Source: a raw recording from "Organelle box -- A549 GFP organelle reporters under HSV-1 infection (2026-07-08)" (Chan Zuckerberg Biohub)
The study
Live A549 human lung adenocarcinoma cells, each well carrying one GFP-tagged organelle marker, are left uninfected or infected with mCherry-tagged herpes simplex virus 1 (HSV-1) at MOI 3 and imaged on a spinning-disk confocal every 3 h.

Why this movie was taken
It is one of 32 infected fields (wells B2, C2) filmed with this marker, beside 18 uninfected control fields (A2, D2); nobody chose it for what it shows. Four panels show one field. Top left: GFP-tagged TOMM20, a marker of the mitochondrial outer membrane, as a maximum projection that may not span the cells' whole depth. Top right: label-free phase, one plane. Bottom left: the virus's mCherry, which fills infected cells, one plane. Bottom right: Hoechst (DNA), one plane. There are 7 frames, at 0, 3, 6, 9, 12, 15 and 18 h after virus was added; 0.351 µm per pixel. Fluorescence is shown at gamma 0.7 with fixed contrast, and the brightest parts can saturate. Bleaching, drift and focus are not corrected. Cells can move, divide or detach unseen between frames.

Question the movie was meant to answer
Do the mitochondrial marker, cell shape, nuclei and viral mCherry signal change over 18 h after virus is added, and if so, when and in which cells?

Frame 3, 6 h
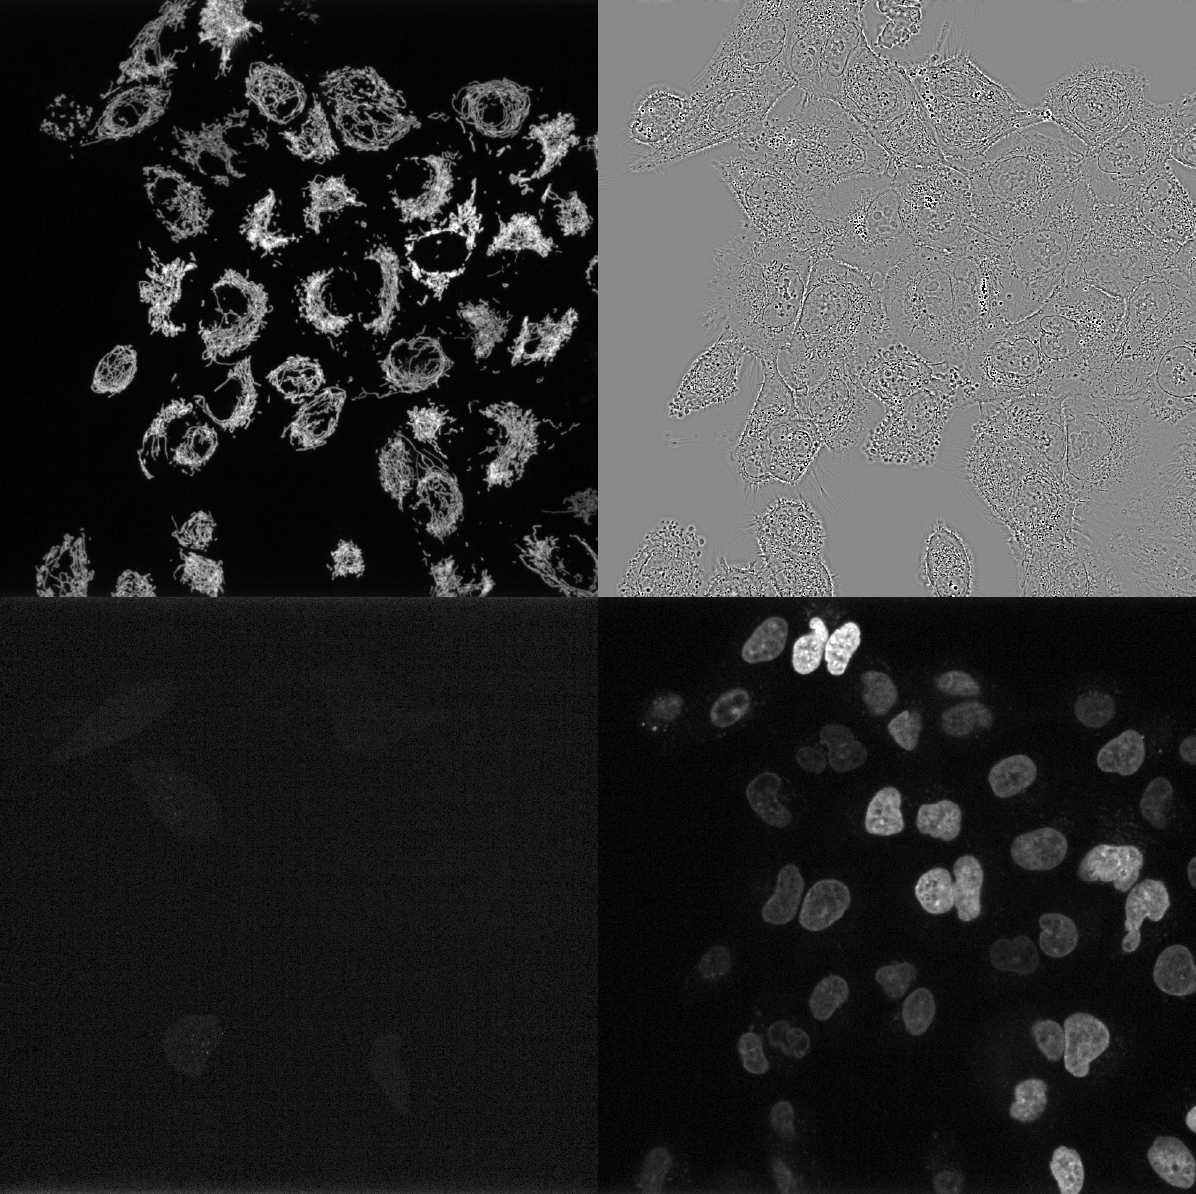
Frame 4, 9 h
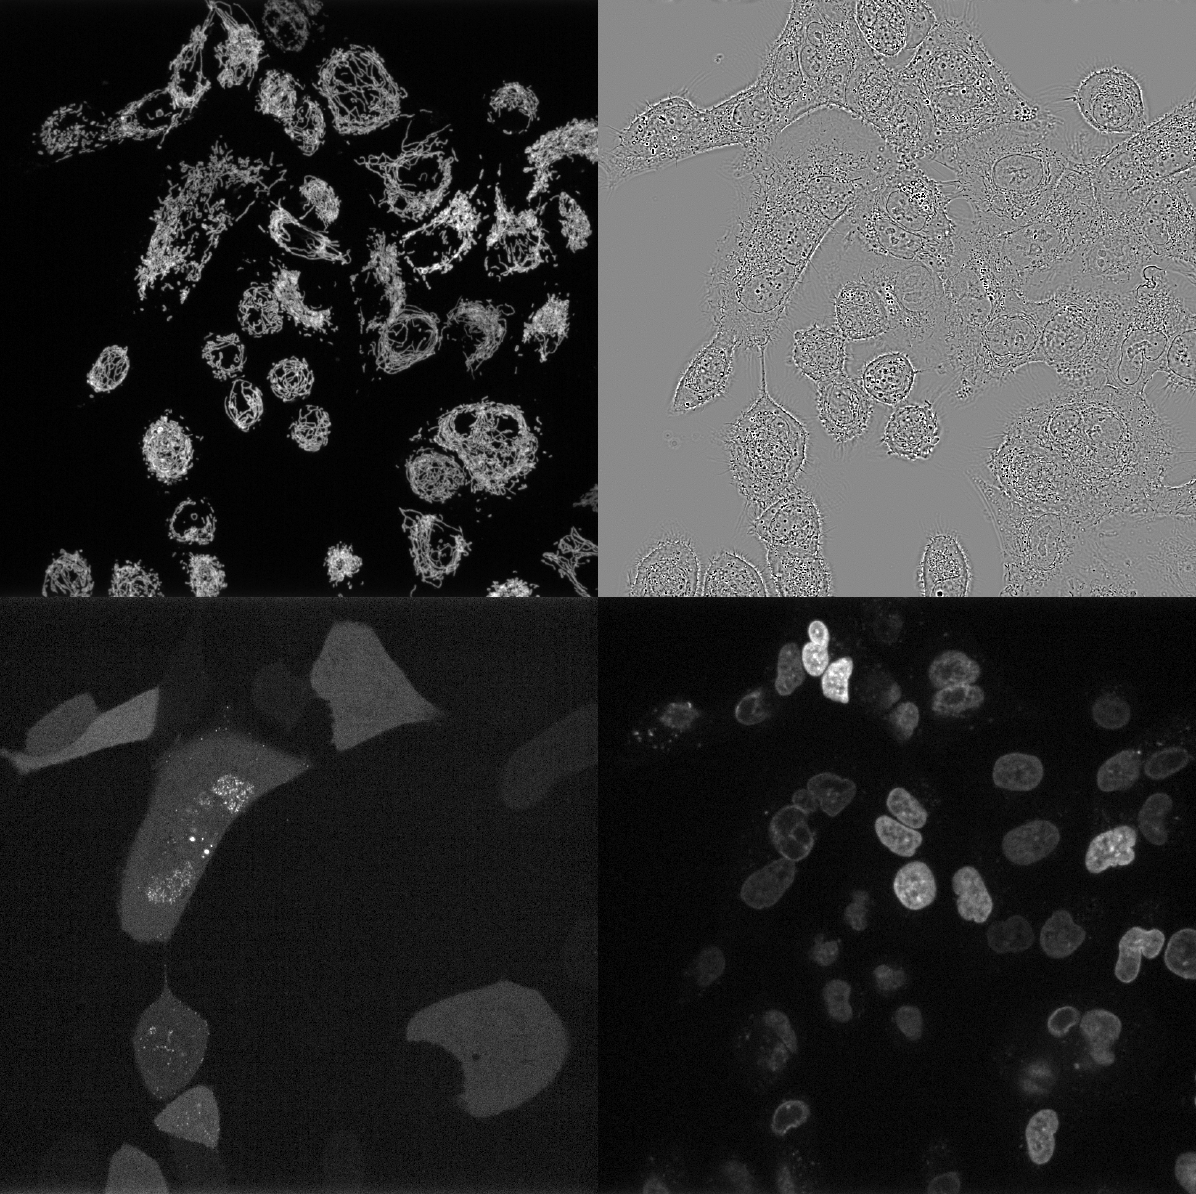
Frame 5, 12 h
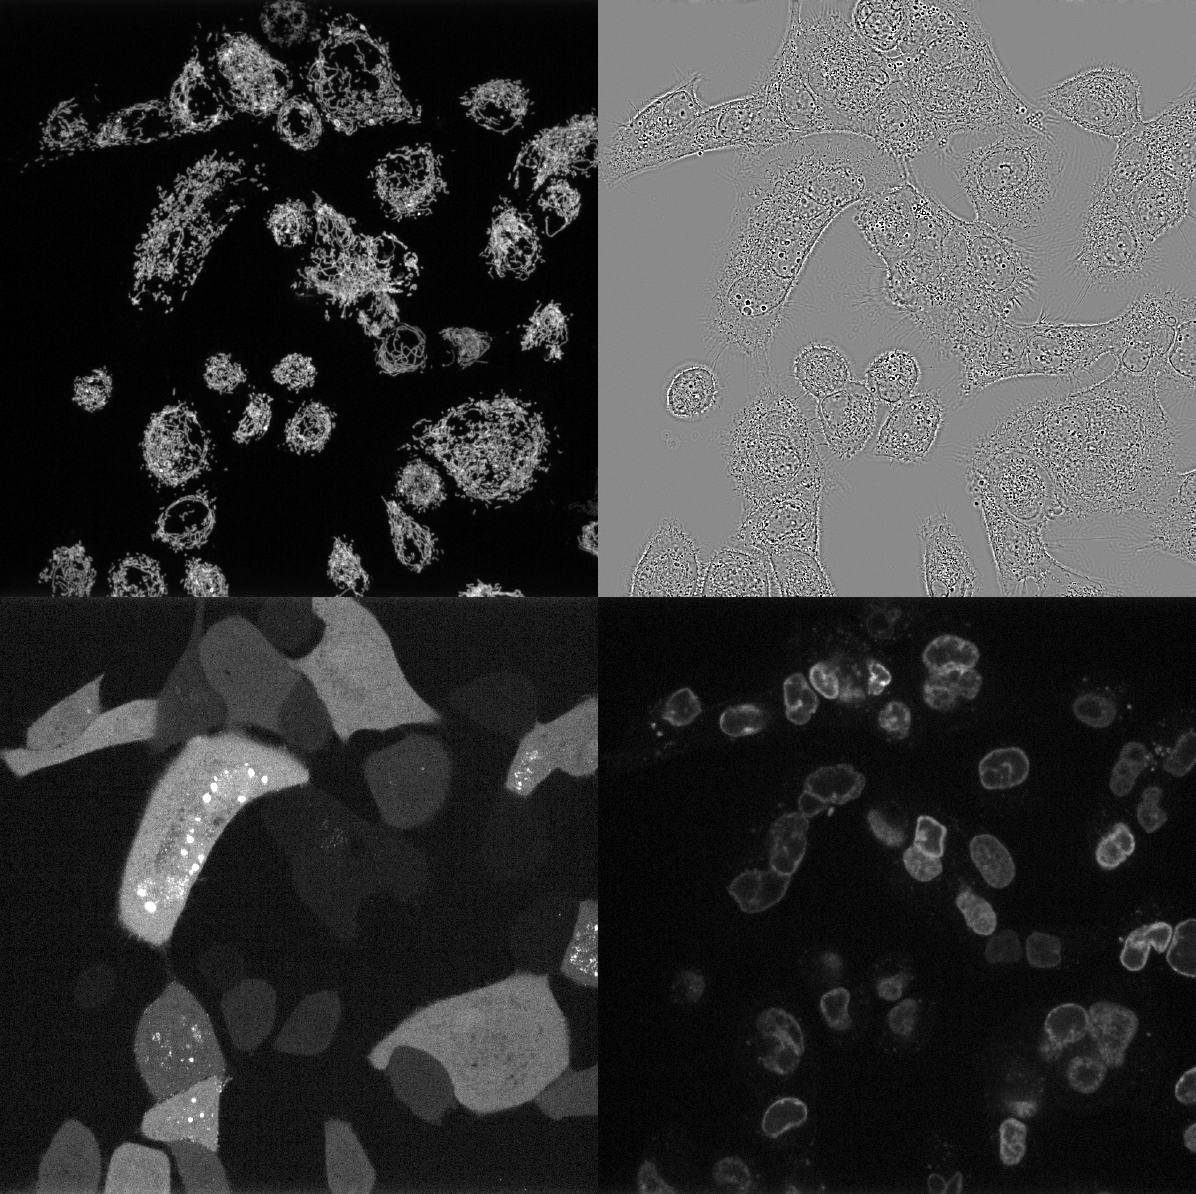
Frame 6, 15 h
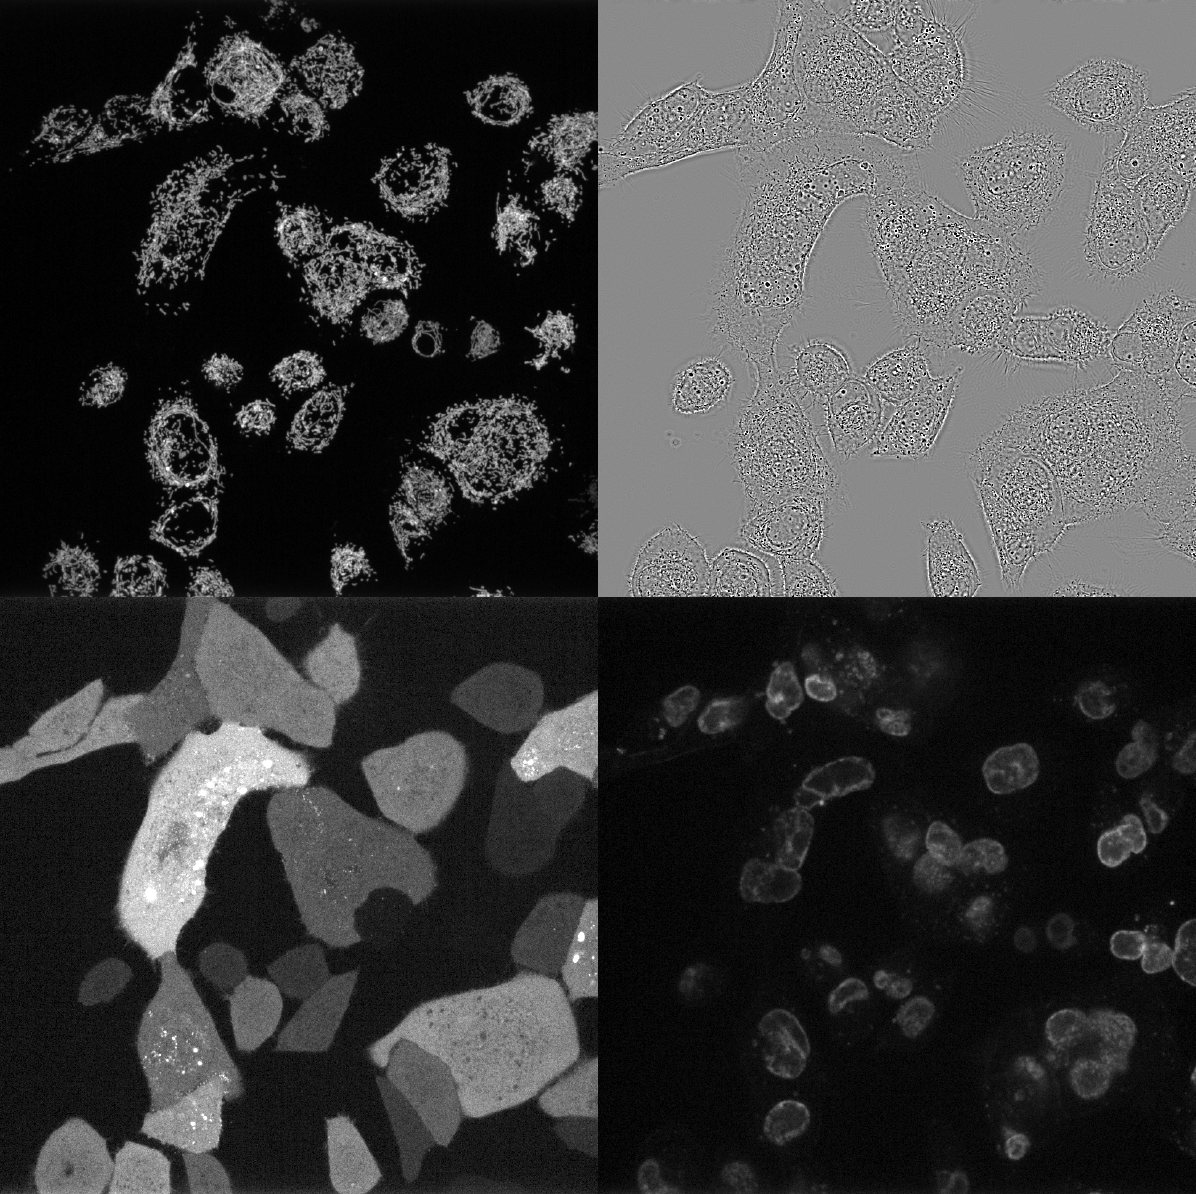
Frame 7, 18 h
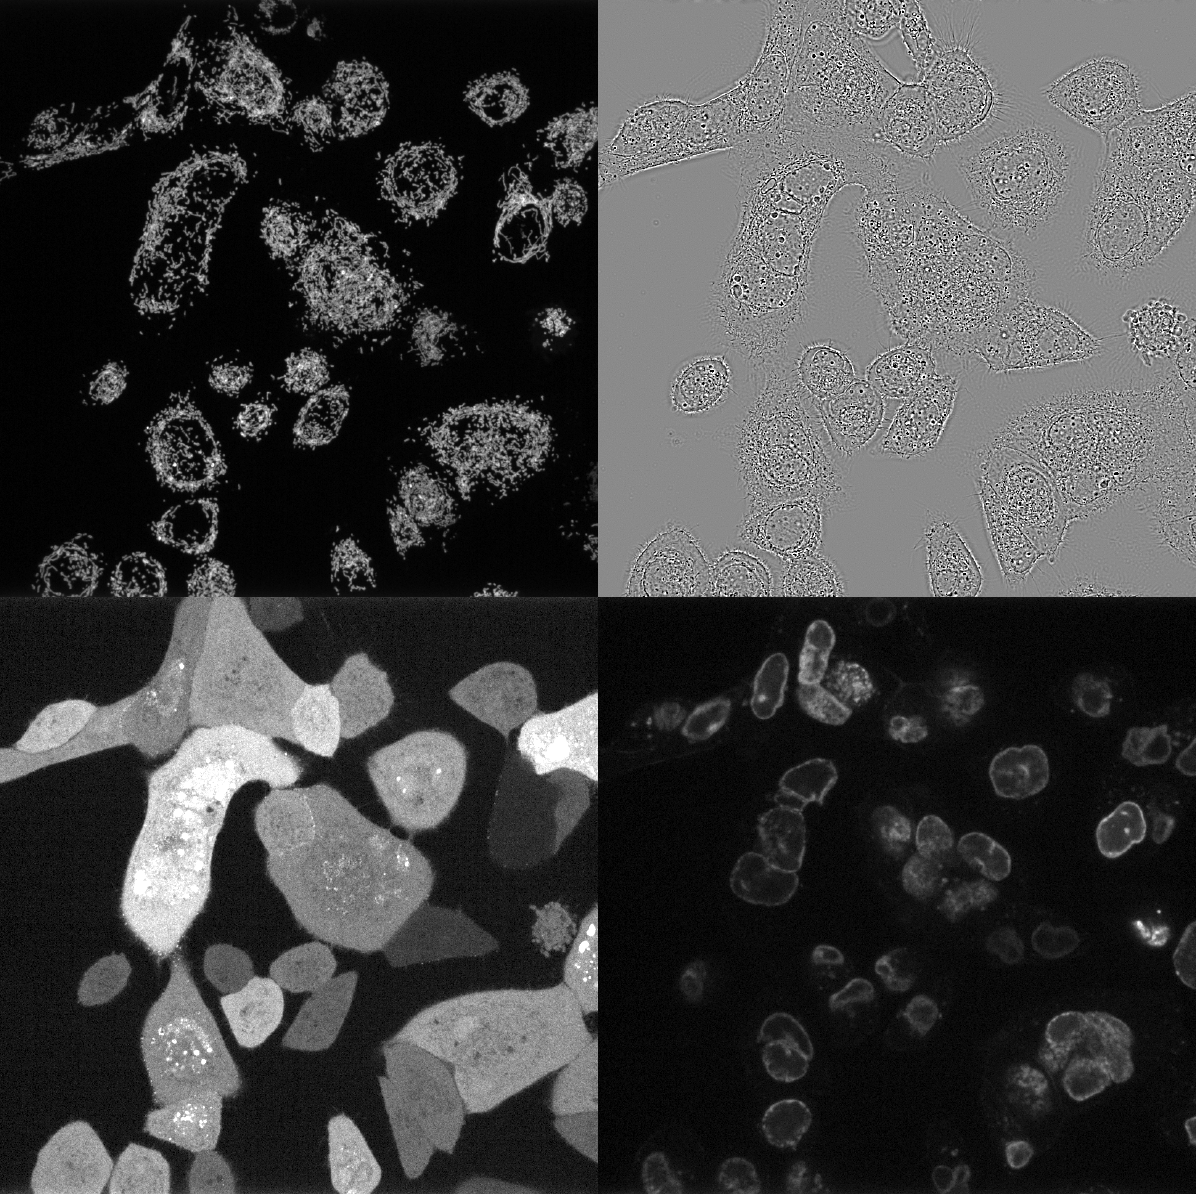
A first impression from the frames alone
Nucleus-sized clusters of fine mCherry puncta precede large bodies, and may recur in a later-infected syncytium. At 9 h the upper-left body has two tight clusters of fine puncta over nuclei. At 12 h these are replaced by fewer, larger bodies lined up over and beside the nuclei. At 18 h the central body, which became positive later, shows a fine punctate patch over its nuclear cluster, possibly the first step of the same sequence delayed by several hours. If so, this is a stage-linked process and not random aggregation. Candidates are nuclear or perinuclear viral assemblies that are exported and coalesce, or reporter that is first scattered and then collected in lysosomes or at a microtubule-organising centre.

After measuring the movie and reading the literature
Red viral specks fill nuclei, then brighter bodies
In one fused herpes-infected lung cell the virus's red label first appeared as fine specks filling two nuclei and, three hours later, as brighter, rounder bodies in the same nuclei; a few cells in three other infected fields look similar, but display saturation prevents proof that the bodies grew.

HSV-1 builds its capsids in the nucleus, so the first question is whether the red specks are in nuclei or merely over them. In the upper-left syncytium at 9 h they fill two Hoechst-outlined nuclei in the same plane of view. Of 51 spots, 48 lie in a nuclear mask covering 38.5% of the cell, and few panel shifts do as well. At 12 h the same nuclei carry brighter, rounder bodies, 20 of 20 in the mask. That much is seen.

Enlargement is weaker than it looks. The later bodies hit the display ceiling, and clipping makes bright objects look larger. When early puncta are simply brightened to match, later bodies are larger in 11 of 15 eye-picked regions; after a fourfold stress, in 1 of 15. Number falls in only 7 of 15. Merging, growth and replacement cannot be separated at 3 h intervals. The channel is one plane, not a projection or average; a changed focus could alter what is seen, and clipping and fixed contrast could produce part of the size change, but not the nuclear register at 9 h.

The central body does not support a delay starting at 18 h. Its fine patch is already in one nucleus at 12 h (7 of 7 in mask), later spots show no nuclear enrichment (21 of 36 in a mask covering 58%), and no large bodies form.

Six cells in three other infected movies look similar by eye. Only three of them, in two movies, have clearly nuclear early puncta, and on two or three objects each. Two uninfected fields show none. At 18 h the automated count finds bodies in 9 of 105 positive regions, an undercount in saturated cells, yet enough to say that this is not a stage every infected cell passes through.

The most likely account, about 55%, is a tagged virion protein going from grainy to aggregated in the nucleus. PMC3432071, which I read, scored HSV-1 nuclei in those classes over time and saw large aggregates that often lack capsids. The tag is not named in the record, so this is inference. Chaperone-rich inclusions and simple clipping remain open; lysosomal collection fits some cells whose clusters lie outside nuclei.

What could be new is that nuclei in one syncytium differ: at 9 h two are grainy while a third holds larger bodies. Two syncytia in single planes make a lead only. Unclipped raw intensities, the tag's identity, and 3D stacks every 10 minutes would decide.

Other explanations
1. Chaperone-rich nuclear inclusions collecting reporter: about 15%. For: nuclear, round. Against: those domains form at 2-3 h at MOI 10 (PMC2752995 abstract), earlier than mCherry here; no marker to test it.
2. Brightening and clipping of unchanged puncta: about 12% for the apparent enlargement. For: 4x simulation equals or exceeds late size in 14 of 15 regions, and matched simulation in 4 of 15. Against: the top nucleus changes from evenly scattered specks to separate round bodies with empty nucleoplasm between, seen by eye only.
3. Lysosome or microtubule-organising-centre collection: about 8% for the main syncytium, more for SM1, o3a and o3b, whose clusters lie largely outside nuclei (6/17, 8/26, 7/19).
4. mCherry in replication compartments: about 5%. Bodies look much smaller than the cleared nuclear interior (inference).
5. Focus change between single planes, or unrelated bodies replacing the puncta: about 5%; cannot be excluded at 3 h intervals.

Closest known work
Nearest: PMC3432071 (opened). Fixed Vero cells with tagged or untagged HSV-1 VP26, classed none, single, grainy ('many capsids filling the entire nucleus') or aggregate; GFP-tagged virus had aggregates in 25% of nuclei at 6 h and 70% by 10 h, wild type its first few at 12 h. Same: grainy nuclei and later intranuclear aggregates. Differs: fixed populations and known tag, against the same nuclei followed here in A549 syncytia with an unknown tag. It concludes that aggregates are not assembly sites but may be dead-end products.
PMC2913958 (opened): GFP-UL35 virus gives nuclear punctate spots, and aggregation in fibroblasts; no same-nucleus sequence in passages read.
PMC7948757 (opened): gC-mCherry gathers beside the nucleus, not inside.
PMC12716837 (opened): eYFP-VP26 nuclear capsids; no growth sequence in passages read.
PMC12204162 (opened) and PMC2752995 (abstract only): chaperone-rich nuclear domains.
de Oliveira 2008, 'Live visualization of herpes simplex virus type 1 compartment dynamics' (PMC2346754), could not be opened and may already show the live sequence.
Left as new: at most, differing states of nuclei within one syncytium, seen in two syncytia.

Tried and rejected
Field-wide nuclear enrichment: maxima ring cell edges once cells brighten; pooled 15-18 h counts are at or below chance. Strong spots were enriched in the main movie early (9 h 16 of 18, expected 5.7; 12 h 44 of 56, expected 18.5) but not in other3 at 12 h (2 of 18, expected 5.6).
Lower-right syncytium as negative control: size detector returned spurious large objects from cell edges, so absence of bodies there rests on the eye.
Size change: FWHM rose in 10 of 12 regions but the saturation simulation removes confidence (1 of 15 at 4x). Upper-left counts at 15-18 h discarded: bright background. My first reading that all the repeats were nuclear was withdrawn after a check. 'Fewer' is not general: object number fell in 7 of 15 regions. A check returned no output.

